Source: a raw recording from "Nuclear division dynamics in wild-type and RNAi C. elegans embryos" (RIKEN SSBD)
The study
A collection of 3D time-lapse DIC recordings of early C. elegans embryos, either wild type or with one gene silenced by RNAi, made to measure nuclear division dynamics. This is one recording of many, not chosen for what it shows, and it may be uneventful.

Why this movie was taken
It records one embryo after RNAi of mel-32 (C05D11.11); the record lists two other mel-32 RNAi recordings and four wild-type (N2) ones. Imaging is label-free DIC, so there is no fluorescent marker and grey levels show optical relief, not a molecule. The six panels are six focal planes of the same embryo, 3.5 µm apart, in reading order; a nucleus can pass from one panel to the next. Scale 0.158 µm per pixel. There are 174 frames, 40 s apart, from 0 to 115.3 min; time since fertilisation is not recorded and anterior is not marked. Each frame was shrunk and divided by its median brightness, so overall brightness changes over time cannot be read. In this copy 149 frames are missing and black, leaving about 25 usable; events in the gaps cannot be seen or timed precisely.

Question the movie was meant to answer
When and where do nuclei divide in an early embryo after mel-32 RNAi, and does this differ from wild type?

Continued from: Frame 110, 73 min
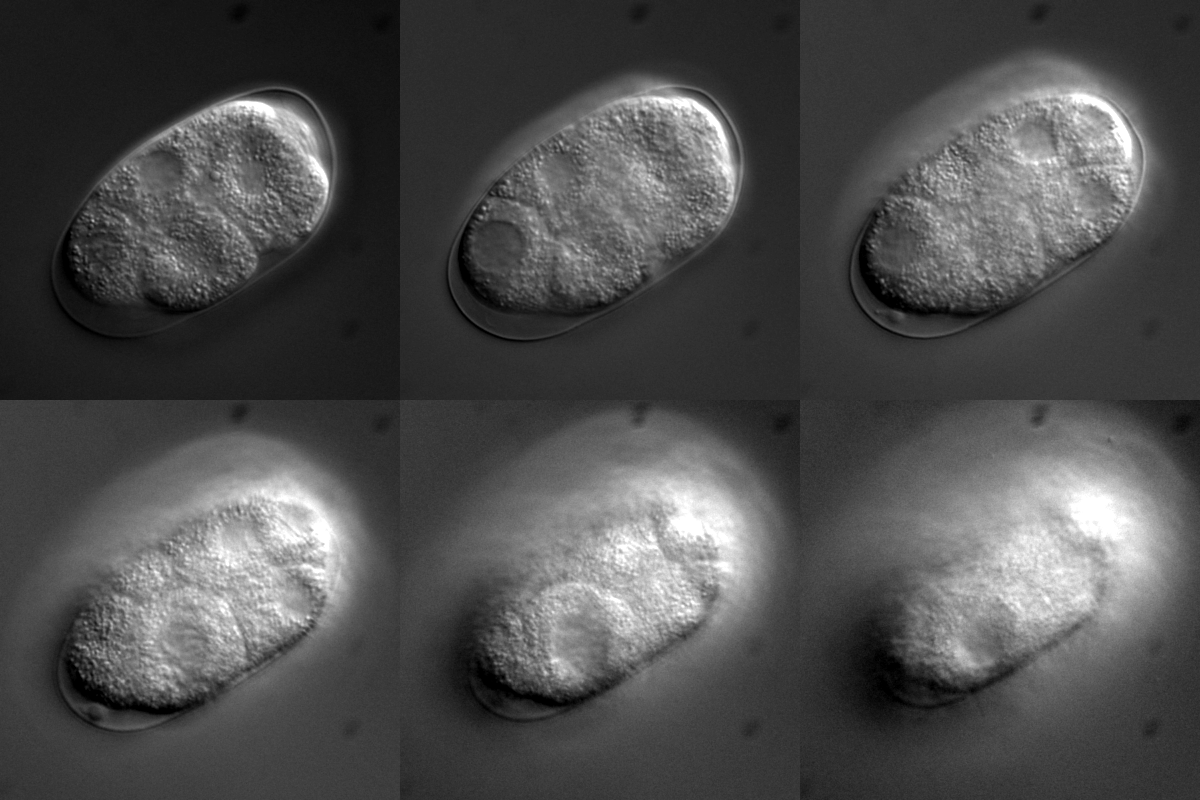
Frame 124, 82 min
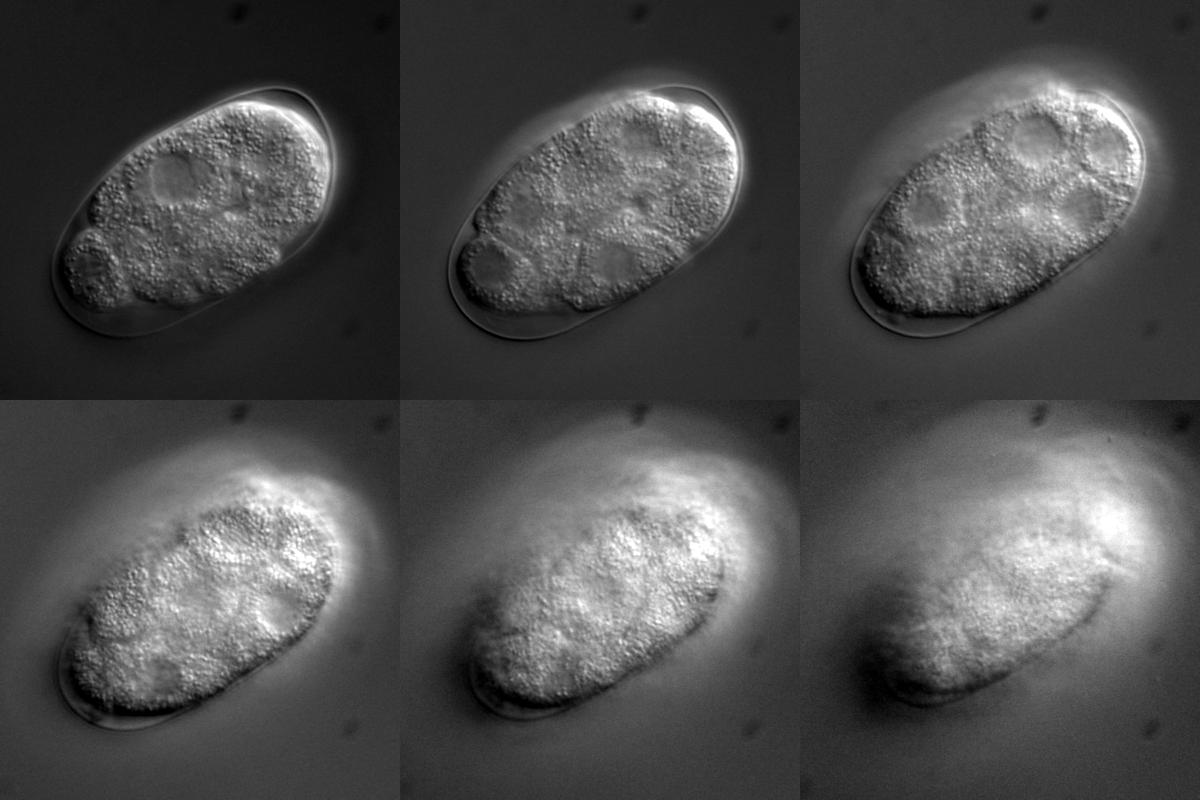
The AB descendants have gone through another mitosis while the posterior cells stayed in interphase, so the lineages are now dividing out of step. By 76 min the large, sharp nuclei of the anterior cell and of the deep central cell had both dissolved into diffuse clearings, which fits near-synchronous envelope breakdown and supports the prophase reading at 73 min. By 82 min smaller cells with smaller, newly formed nuclei occupy the anterior half, including a rounded one against the anterior cortex. If all four AB cells divided, the embryo has about 12 cells, although I cannot trace every daughter.

Several posterior nuclei, probably those of MS, E, C and P3, persist throughout, and two have become large and sharp-edged, as expected late in their cycles. In wild type, AB cells also divide first, partly because AB inherits more of the cell-cycle drivers PLK-1 and CDC-25. That order appears intact after *mel-32* RNAi, but the pace does not match the controls. This breakdown came about 55 min after the zygote's, against 41–43 min in three wild-type recordings. The slowing could come from the knockdown or from temperature. Mitosis itself was quick: two AB nuclei went from intact envelopes to probable daughters within 9 min.

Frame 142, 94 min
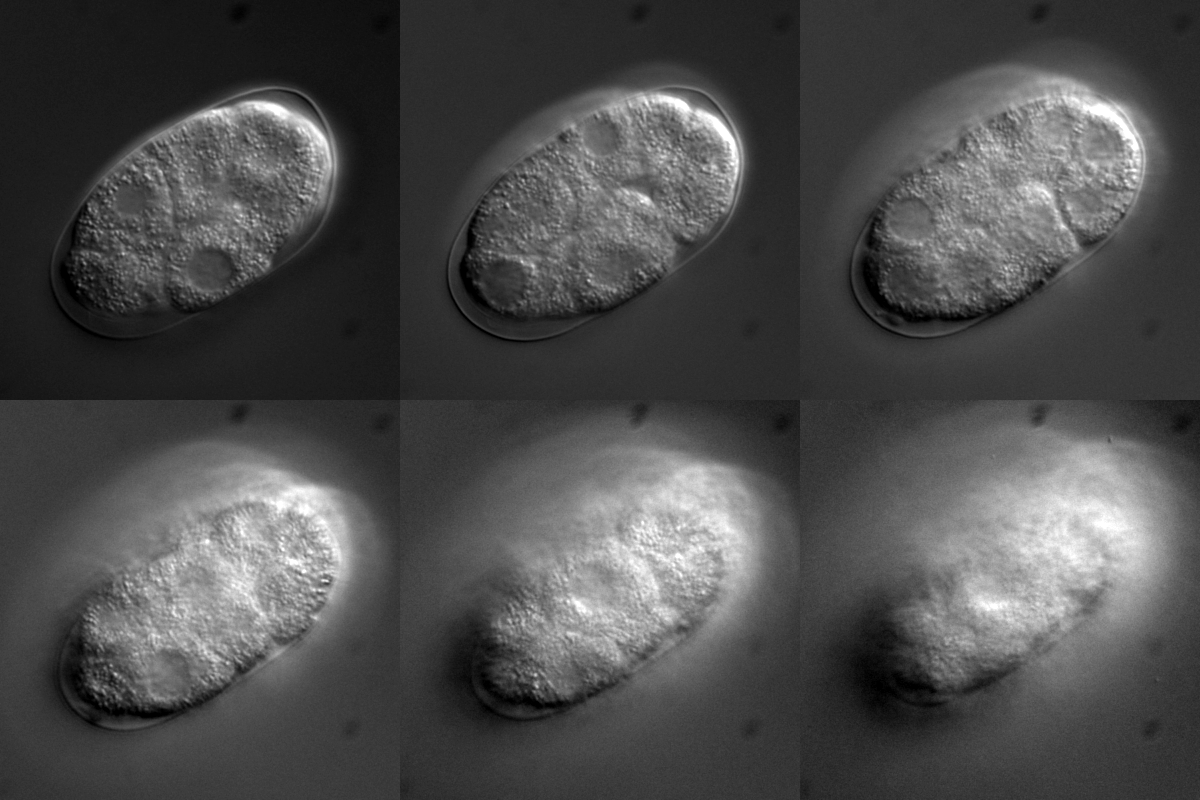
The late-cycle pair has probably divided next, while AB descendants move through interphase toward another mitosis. The two large, sharp nuclei seen at 82 min along one flank, probably those of MS and E, are gone. In the more anterior cell, a membrane now crosses near where the nucleus sat, with a smaller nucleus just anterior to it, which strongly suggests division. The more posterior cell has probably divided too: a smaller nucleus lies nearby one plane shallower, but I cannot pair daughters, and the mitoses were unseen.

Several anterior and central nuclei, probably AB descendants, are larger and sharper, as expected late in interphase. Two nuclei near the posterior end persist, plausibly C and P3, the lineages that divide later in wild type. A new bright boundary surrounds a smooth central region, perhaps a rounded mitotic cell or tightly apposed neighbours.

The AB-then-MS/E order therefore appears preserved after *mel-32* RNAi, although modest cell-cycle delays remain possible.

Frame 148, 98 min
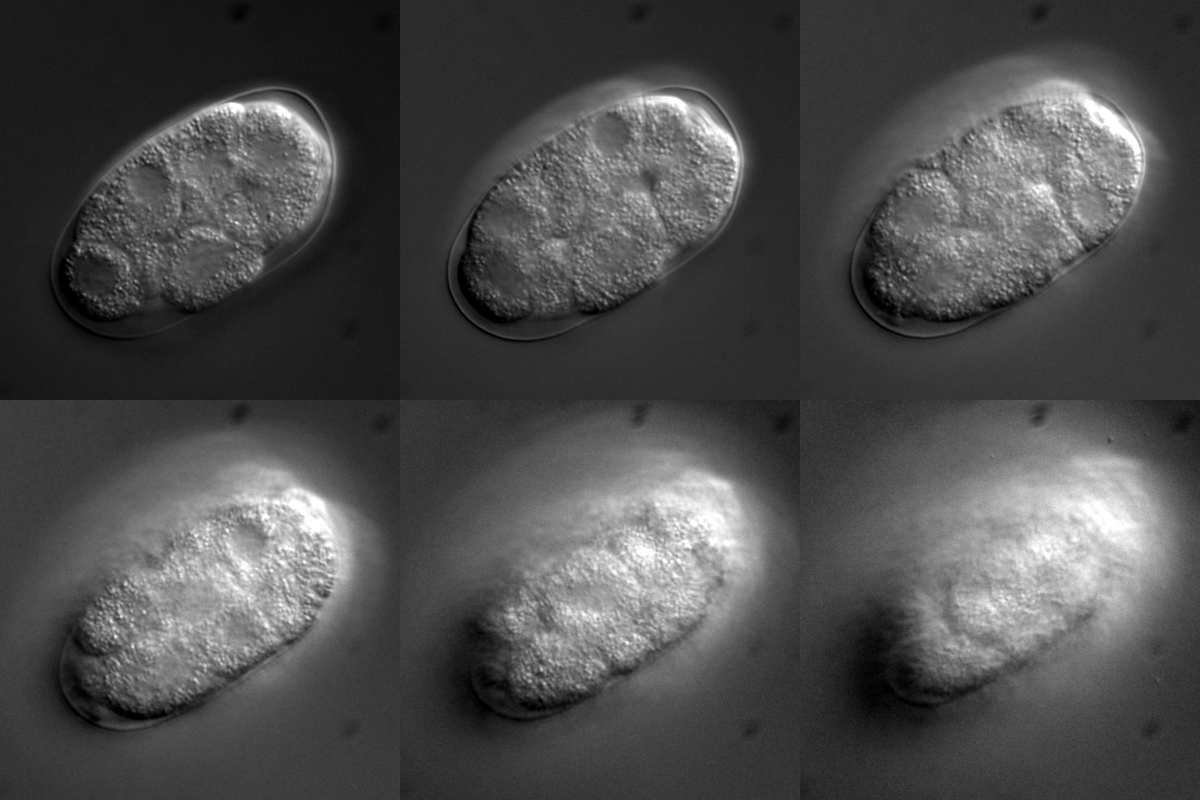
The AB descendants are now entering their next mitosis, probably the 8-to-16 AB-cell round. The shallow flank cell that had a large, sharp nucleus at 94 min now has a broad, diffuse clearing and a rounder outline. The sharp discs in at least two other anterior cells, in the third and fourth planes, have also blurred into clearings. Together these fit near-synchronous envelope breakdown and mitotic rounding, although cell tilt could blur any one nucleus. A curved cell boundary in the deepest plane may mark another rounded cell.

The most anterior cell still has a large, granule-ringed nucleus, probably the one seen a plane deeper at 94 min, so it is perhaps in prophase. Two posterior nuclei remain distinct, supporting continued lineage asynchrony. I see no completed division.

The previous AB breakdown fell around 73–76 min, giving a cycle of roughly 18–25 min. The same cycle takes about 16–18 min in three wild-type recordings, so this one is probably longer, although the gap leaves the size of the difference open. *mel-32* RNAi has therefore not stopped DNA replication here.

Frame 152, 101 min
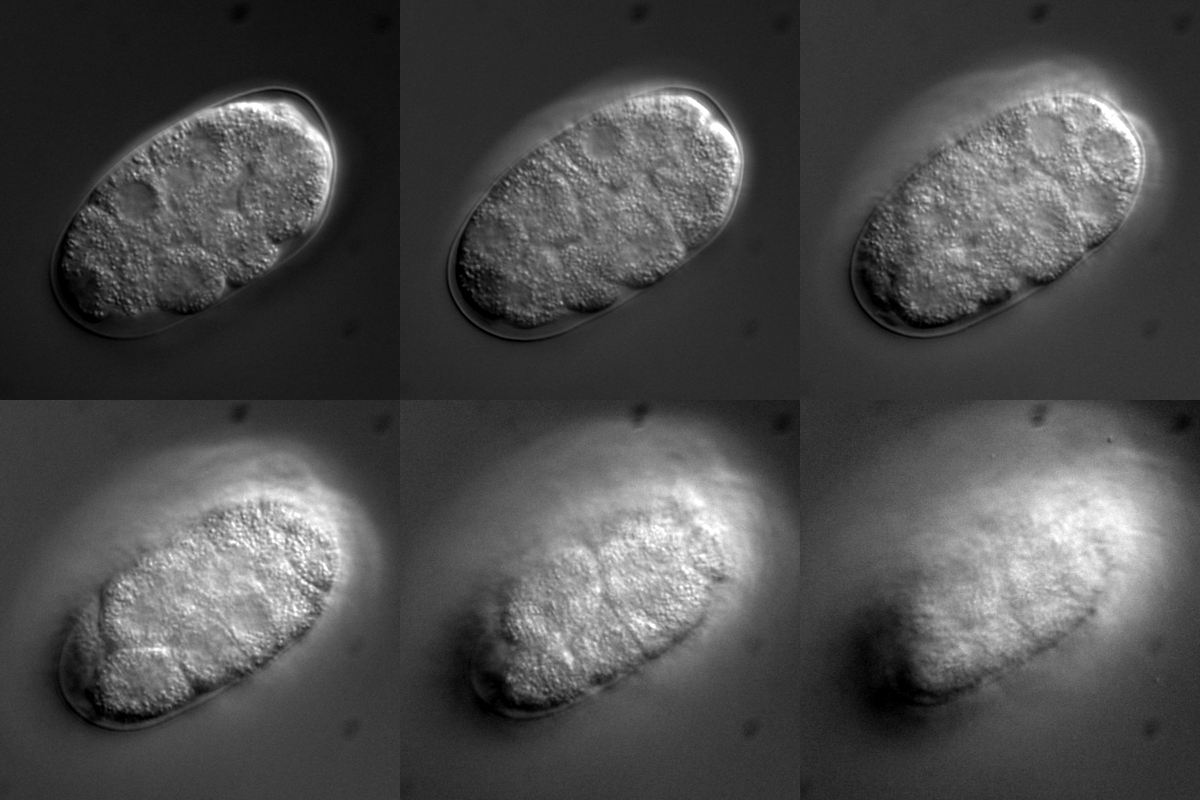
The AB descendants are completing mitosis, with cytokinesis now splitting several of them. The shallow flank cell, which held a diffuse clearing at 98 min, has given way to smaller, rounded lobes separated by a fresh notch, supporting the earlier reading of envelope breakdown. In the fourth plane, new membranes appear centrally by 99 min. By 101 min one outlines a small cell near the anterior end, and another crosses the middle of the embryo one plane deeper. Actomyosin rings probably closed these furrows, although I cannot pair every daughter.

The most anterior cell lags slightly. Its nucleus was still a sharp disc at 98 min, when the flank cell was already in mitosis. By 99 min that disc has softened into a broader clearing, probably as its envelope breaks down, and it is gone by 101 min. A wild-type recording shows a similar lag of one to three minutes in its most anterior AB cell, so this need not be a defect. Several nuclei elsewhere remain intact, including a sharp one on the opposite flank and a posterior group now clearest in the third plane, which fits lineage asynchrony.

Mitotic exit within about 3 min gives no sign of mitotic arrest after *mel-32* RNAi.

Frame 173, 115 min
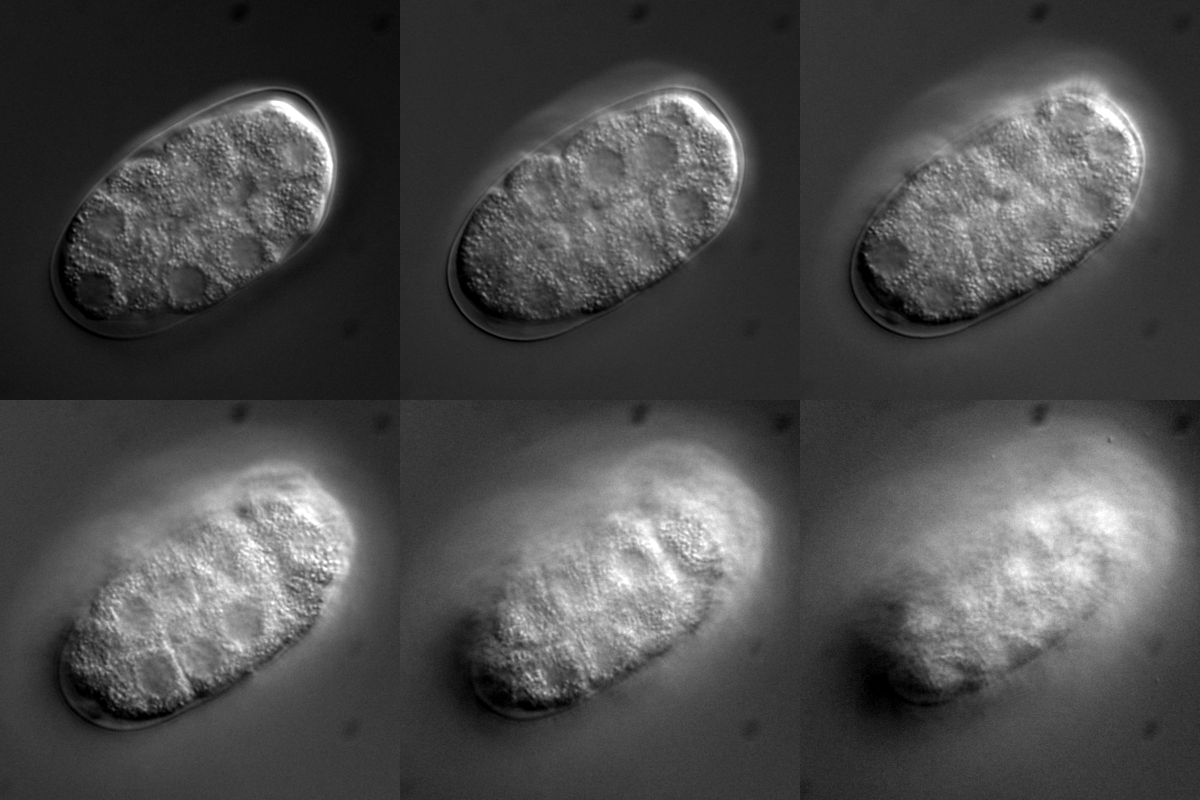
The AB descendants have finished the division seen at 101 min and are now in a shared interphase. By 103 min small nuclear discs are visible in several cells, including the shallow flank cell whose cytoplasm was cleared at 98 min. By 115 min those discs are larger and sharply bounded, as expected when rebuilt nuclei import protein and replicate DNA. In the fourth plane two anterior cells now lie either side of a straight membrane, each with its own nucleus, a likely sister pair.

I can make out at least 15 nuclei across the planes, so the embryo probably has about 24 cells. The flank notches have flattened and the posterior gap has narrowed, fitting cells that lose mitotic rounding and press together. Several nuclei crowd the posterior third, so C or P3 may have divided in the gap, but I cannot trace them.

*mel-32* RNAi has allowed repeated divisions without evident arrest, though at a slower pace than in wild-type recordings. The lethality known from other work may therefore arise later, or knockdown may be partial.

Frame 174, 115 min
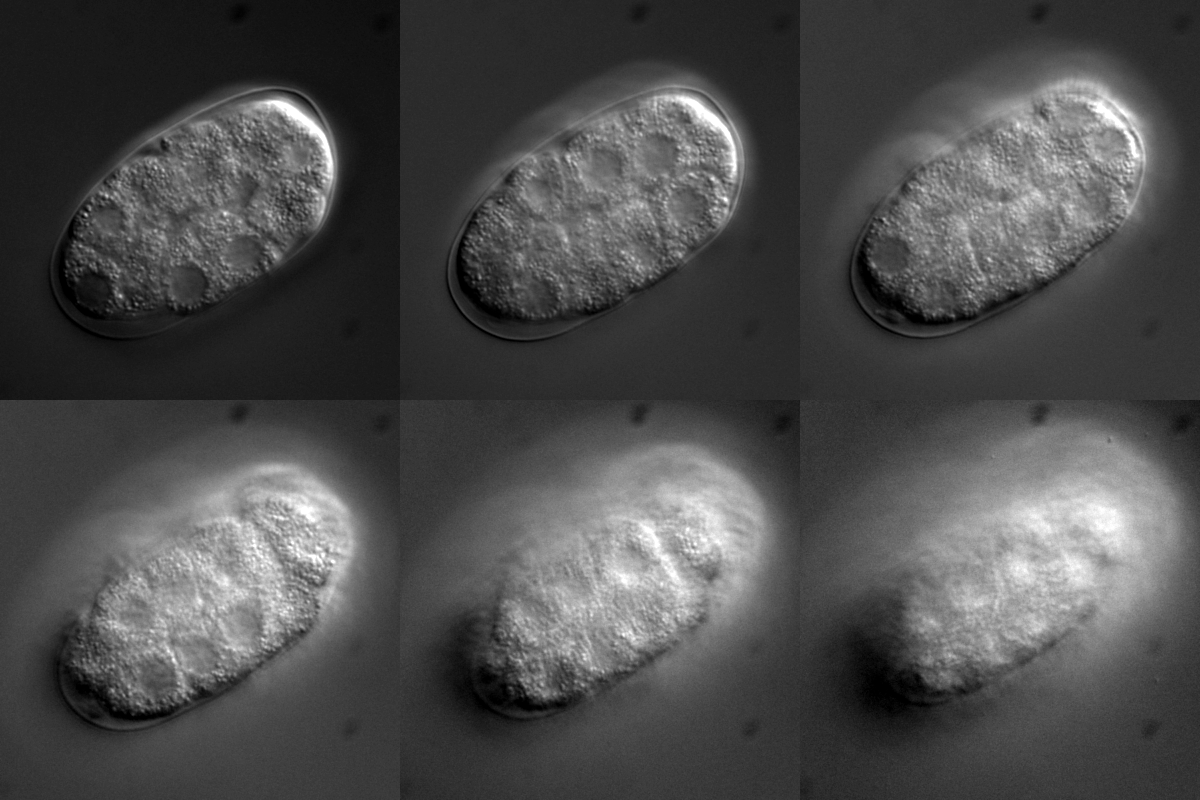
The embryo stays in the shared interphase described just before, and over one sampling interval no cell visibly enters or completes division. Flank nuclei in the shallowest plane remain smooth and sharply bounded, so their envelopes are still intact. A posterior nucleus in the second plane looks slightly larger and more clearly ringed by granules, perhaps from continued growth. However, an anterior nucleus also becomes clearer in that plane while the straight membrane between the two presumed anterior sisters fades two planes deeper. The stack as a whole has not changed depth, so slight rolling of individual cells could explain these changes, and the fading membrane should not be read as fusion.

The recording ends before the next AB mitosis, about 17–21 min after the last envelope breakdown began, so it cannot give that cycle's length. Overall, this embryo kept dividing with apparent lineage asynchrony after *mel-32* RNAi. Its cycles ran slower than those of wild-type recordings, but temperature and knockdown strength are unknown, so the cause remains open.

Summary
Early *C. elegans* embryos divide without growing. PAR polarity, spindle positioning and unequal cell-cycle timing turn one zygote into lineages that divide at different times.

This zygote formed a deep, transient pseudocleavage furrow (9 min). Its pronuclei met in the posterior half (15 min), and the pair had moved to the centre with its axis turned by 19 min. By 21 min the envelopes had broken down and a spindle lay along the long axis, already displaced posteriorly. An asymmetric division gave a larger AB and a smaller P1 by 27 min. The embryo was a four-cell diamond by 49 min and probably had seven or eight cells by 67 min.

The lineages then fell out of step. Two AB descendants lost their nuclei by 76 min and had probable daughters by 82 min, while posterior nuclei persisted. MS and E probably divided by 94 min. AB descendants lost their nuclei again between 94 and 98 min and were cleaving by 101 min. By 115 min they shared an interphase, with at least 15 nuclei visible and probably about 24 cells. Lineage names rest on position and division order, not complete tracing.

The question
This movie answers partly. Nuclei divided asymmetrically along the long axis between 19 and 27 min, then in both cells between 31 and 49 min. A third round fell mostly between 53 and 67 min. AB descendants divided around 76–82 and 98–101 min, and probably MS and E between 82 and 94 min. The clearest evidence is at 21, 27, 49, 76, 82, 98 and 101 min.

Division order and placement resemble wild type, and nothing arrested, but the pace is slower. From the zygote's envelope breakdown to that of the four AB cells took about 55 min here, against 41–43 min in three N2 recordings. ABa and ABp were still intact at about 33 min, when N2 cells had lost their envelopes at 28–29 min. The next AB cycle was 18–25 min, against 16–18 min. A second *mel-32* embryo with the same date code was also slow, at 47 min or more. In the third, from another date, the interval lay between 41 and 54 min, so it may not have been slow. None of the N2 recordings shares the date code of the slow pair, and temperature is unrecorded, so the slowing cannot yet be assigned to *mel-32*.

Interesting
1. The 9 min pseudocleavage furrow was deep enough to resemble cytokinesis, then relaxed by 15 min. A second *mel-32* embryo with the same date code had a similarly deep furrow. It could reflect strong anterior actomyosin contractility, or ordinary variation. The three N2 recordings compared begin after this stage, so I am confident of the furrow but not of any link to *mel-32*. Furrow depth could be compared in earlier N2 and RNAi recordings, with NMY-2::GFP reporting myosin.

2. The most anterior AB descendant still had a sharp nucleus at 98 min, when a flank relative was already in mitosis, and lost it by 101 min. A similar lag in one N2 recording suggests a normal timing difference rather than replication stress in one cell. Confidence is moderate, because cell tilt affects nuclear clarity. Histone and PCNA reporters, with and without a checkpoint kinase such as ATL-1 or CHK-1, would test whether the overall slowing reflects replication stress.

3. The anterior gap inside the shell was wide at 27 and 67 min and appeared narrower by 115 min, as cells flattened together. Changing tension and adhesion could explain this, although osmotic volume change could too. Confidence is low to moderate for the narrowing and low for its cause. Membrane-labelled 3D segmentation would measure cell volume and contact area.

